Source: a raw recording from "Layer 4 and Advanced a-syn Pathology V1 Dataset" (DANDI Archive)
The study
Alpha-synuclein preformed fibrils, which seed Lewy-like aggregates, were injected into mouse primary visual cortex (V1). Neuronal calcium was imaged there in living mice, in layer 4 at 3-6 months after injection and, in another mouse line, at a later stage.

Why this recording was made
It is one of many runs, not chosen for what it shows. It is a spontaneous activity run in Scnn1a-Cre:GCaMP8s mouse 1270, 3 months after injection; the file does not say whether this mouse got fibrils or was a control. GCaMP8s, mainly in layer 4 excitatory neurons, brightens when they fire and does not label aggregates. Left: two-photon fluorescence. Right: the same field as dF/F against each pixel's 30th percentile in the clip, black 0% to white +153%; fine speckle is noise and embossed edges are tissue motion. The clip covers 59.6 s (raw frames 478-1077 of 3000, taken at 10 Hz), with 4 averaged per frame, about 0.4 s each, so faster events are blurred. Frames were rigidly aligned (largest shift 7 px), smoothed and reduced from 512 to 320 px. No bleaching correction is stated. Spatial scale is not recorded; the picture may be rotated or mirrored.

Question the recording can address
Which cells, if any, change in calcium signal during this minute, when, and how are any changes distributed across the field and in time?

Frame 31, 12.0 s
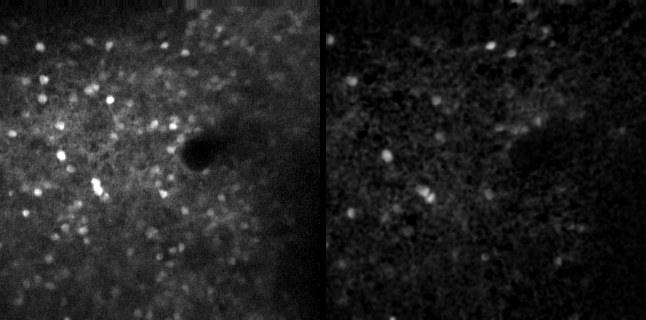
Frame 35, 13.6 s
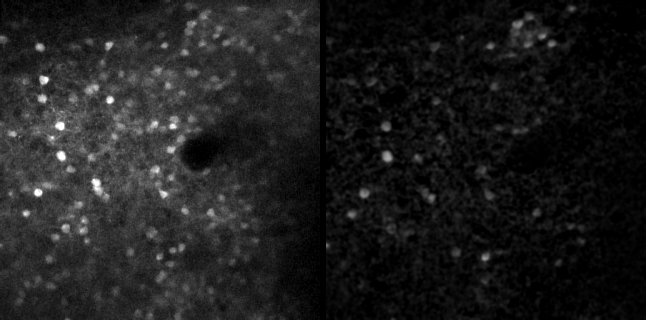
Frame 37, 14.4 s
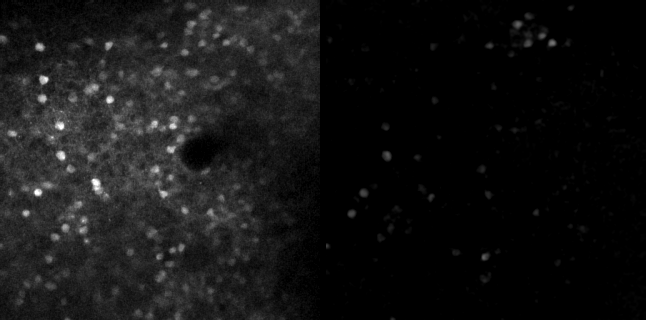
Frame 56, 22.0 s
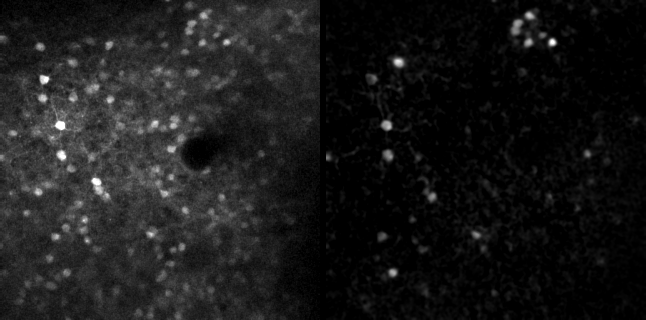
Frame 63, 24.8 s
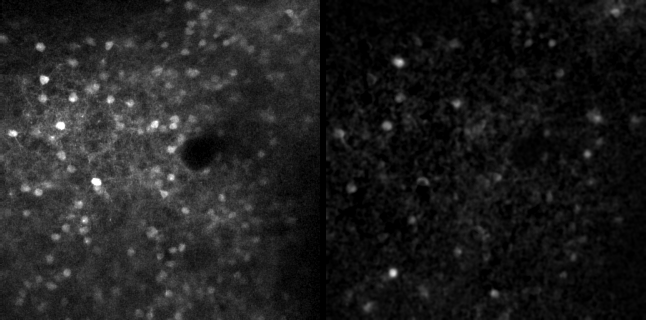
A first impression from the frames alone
One compact cluster ramps up together, stays active for about 10 s and fades gradually, while other active sets are intermixed. Seen: several neighbouring somata rise by 13.2-13.6 s, are strongest near 19.6-20.4 s with a faint local diffuse halo, and are faint by 24.8 s. Some of these cells were also raised together at 4.8-6.8 s. Measured for the summary: five cells correlate at a mean of 0.79 after neuropil subtraction, above all 2,000 time-shifted controls, whereas other pairs are near zero at every distance. The episode begins as the movement-related diffuse signal ends, and it grows while the rest of the field is at its quietest. Inference: this may be a subnetwork with common thalamic or recurrent drive, perhaps favoured by the state after movement. Mutual excitation is not shown. The match to the raw edge could be chance, or the edge could be a shadow that makes this region optically distinct.

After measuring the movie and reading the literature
Six neighbouring neurons share one sustained activity bout
In one unstimulated minute in one mouse's visual cortex, six close neighbours (and a dimmer seventh) brightened together for about ten seconds while the cells beside them stayed almost flat; the whole group did this once, so whether it is a lasting group is unknown.

The tests that would decide whether this is a lasting group, namely recurrence in the other 2,400 raw frames and in matched cells of other runs, could not be made. Within this clip the evidence for a lasting group is mixed, and a stricter search weakened it.

Co-active neurons in mouse visual cortex are usually mixed among others. Here six bright neighbours at the top of the field, and a dim seventh, rise between about 15 and 18 s, peak at 17.6-20.8 s and have largely faded by 25 s. All six reach 130-210% above baseline. Six of seven flanking cells stay flat and the other rises slightly. Image shift is under half a pixel. Pairwise correlation is 0.81, unchanged with small cores, full local background subtraction and touching pairs left out; time-shifted traces reach at most 0.57. The faint halo resembles the scatter around a single bright cell.

Is the compactness unusual? For seven cells, none of 1,000 position shuffles matched it. Without the dim cell and touching pairs, p is 0.017-0.030 within 45 px, and within 60 px another patch does better (p=0.17). Five distant cells share the time course. The group is compact, but not unique.

Is it a unit? The earlier event at 5-7 s involved mainly two or three members. Correlation before the bout is 0.56, above most neighbouring sets; after it, 0.15, no better than random. Without the bout itself this is not the best group in the field. Slow events are ordinary in this clip (median width 4.4 s).

The field was quieter during the bout, with 6.9% of other active cells elevated against 12.8% overall. The main rise came 3-6 s after the end of shifting, and one clear offset cannot establish a link to movement. The nearby edge is a static brightness step at the top of the field; its dark side may hide members.

Averaging four frames cannot create such a bout in six cells and spare their neighbours, but the excerpt shows a fifth of the run. Neither of two testable other spontaneous movies had a comparable group; a looser one in this mouse's grating run may be stimulus-driven.

The record reports nothing on this and no source paper was found. Weak local tuning clusters and local recurrent amplification are known in mouse V1, so shared input or local excitation is a reasonable but untested inference. Fibril effects cannot be judged because treatment is not stated.

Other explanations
(a) Chance overlap of slow, independent events in cells that happen to be neighbours, about 15%. For: slow events are ordinary here (median FWHM 4.4 s; 5.6 s in 19 strong other cells), five distant cells match, and the stricter shuffle gives only p=0.017-0.030 at 45 px and 0.17 at 60 px. Against: p=0.001 for seven cells and partial co-activity before the bout.

(b) Cross-talk or shared neuropil glow, about 5% as sole cause. For: background rises 0.26 at 5-7 px, falling smoothly to 0.08 at 16-24 px; (244,42) is slightly raised; the segment at (186,42) follows the group at 0.2 dF/F and is probably halo. The dim seventh cell may be partly contaminated. Against: 6 of 7 flanking cells stay flat and r holds with k=1. The halo profile resembles that of one bright cell (22.9, 15.2, 10.7 against 17.4, 9.8, 6.2 units).

(c) Axial motion or optics of the edge, about 3%. For: baseline steps from about 50-65 to 80-105 near x=187 for y<32. Against: flat neighbours in the same patch. The dark side could hide members, so the sharp left border may be partly optical.

(d) Astrocytes, about 3%. Against: Scnn1a-Cre targeting, compact somata, FWHM like other cells.

(e) Fibril-related hyperactive focus, under 10%, not testable: treatment not stated, aggregates not labelled.

(f) Processing. Averaging four raw frames hides timing under 0.4 s and can raise correlation at that scale, but cannot make a ten-second bout in six cells and not in their neighbours. My traces use the left panel with the gamma undone, so the right panel's per-pixel baseline cannot create them; about 0.1% of pixels were saturated, which may clip peaks. Excerpting matters more: 600 of 3,000 raw frames, so recurrence is unknown.

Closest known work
NEAREST OPENED: PMC4974656 (passages): tuning of mouse V1 pyramidal cells is weakly but significantly clustered over short distances. Same: local functional similarity in mouse V1. Left as new: one spontaneous, sustained bout in one compact group in a mainly layer 4 line; an example, not a new principle.

PMC10774145 (opened, passages): stimulated ensembles activate similarly tuned cells within 30 um and suppress beyond. Differs: optogenetic, and our scale in um is unknown.

PMC9633707 (opened): co-tuned clusters under 20 um in L2/3 of S1; cites V1 clusters at 5-40 um. Differs: area, layer, evoked.

PMC4725109 (opened): anaesthetised cat V1; spontaneous correlations depend less on distance. Differs: species, state, scale.

PMC8643497 (opened): striatal fibrils raise S1 correlations during whisking, not while stationary. Differs: region, layer, no compact cluster.

PMC9974100 (opened): synchronised S1 activity in a pain model. Differs: area and broad synchrony.

PMC5078743 (abstract only): minicolumn-scale clustering of orientation preference in mouse V1. PMC8376248 (abstract only): L2/3 ensembles in mouse V1, some stable for weeks, some transient.

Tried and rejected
Came out against or neutral: stricter position shuffles (p 0.017-0.030 at 45 px, 0.17 at 60 px) and the same search without frames 34-63, where this group is never the best. With no neuropil subtraction p is 0.003, but that version picked the probable halo segment (186,42) as a member, so I do not rely on it. A count of neighbours with r>0.6 did not separate the group from shuffles (7 against shuffle 95% of 7). Late-clip correlation gave no support. Registration to the same mouse's other runs failed. A wave is not supported: (216,35) and (227,42), about 13 px apart, peak 3.2 s apart. A check stopped on a smoothing bug and was rerun as a check.

Needed but not possible: the other 2,400 raw frames, matched cells in other runs, behaviour or pupil records, a z-stack for axial motion, tuning, and stimulation of one member.

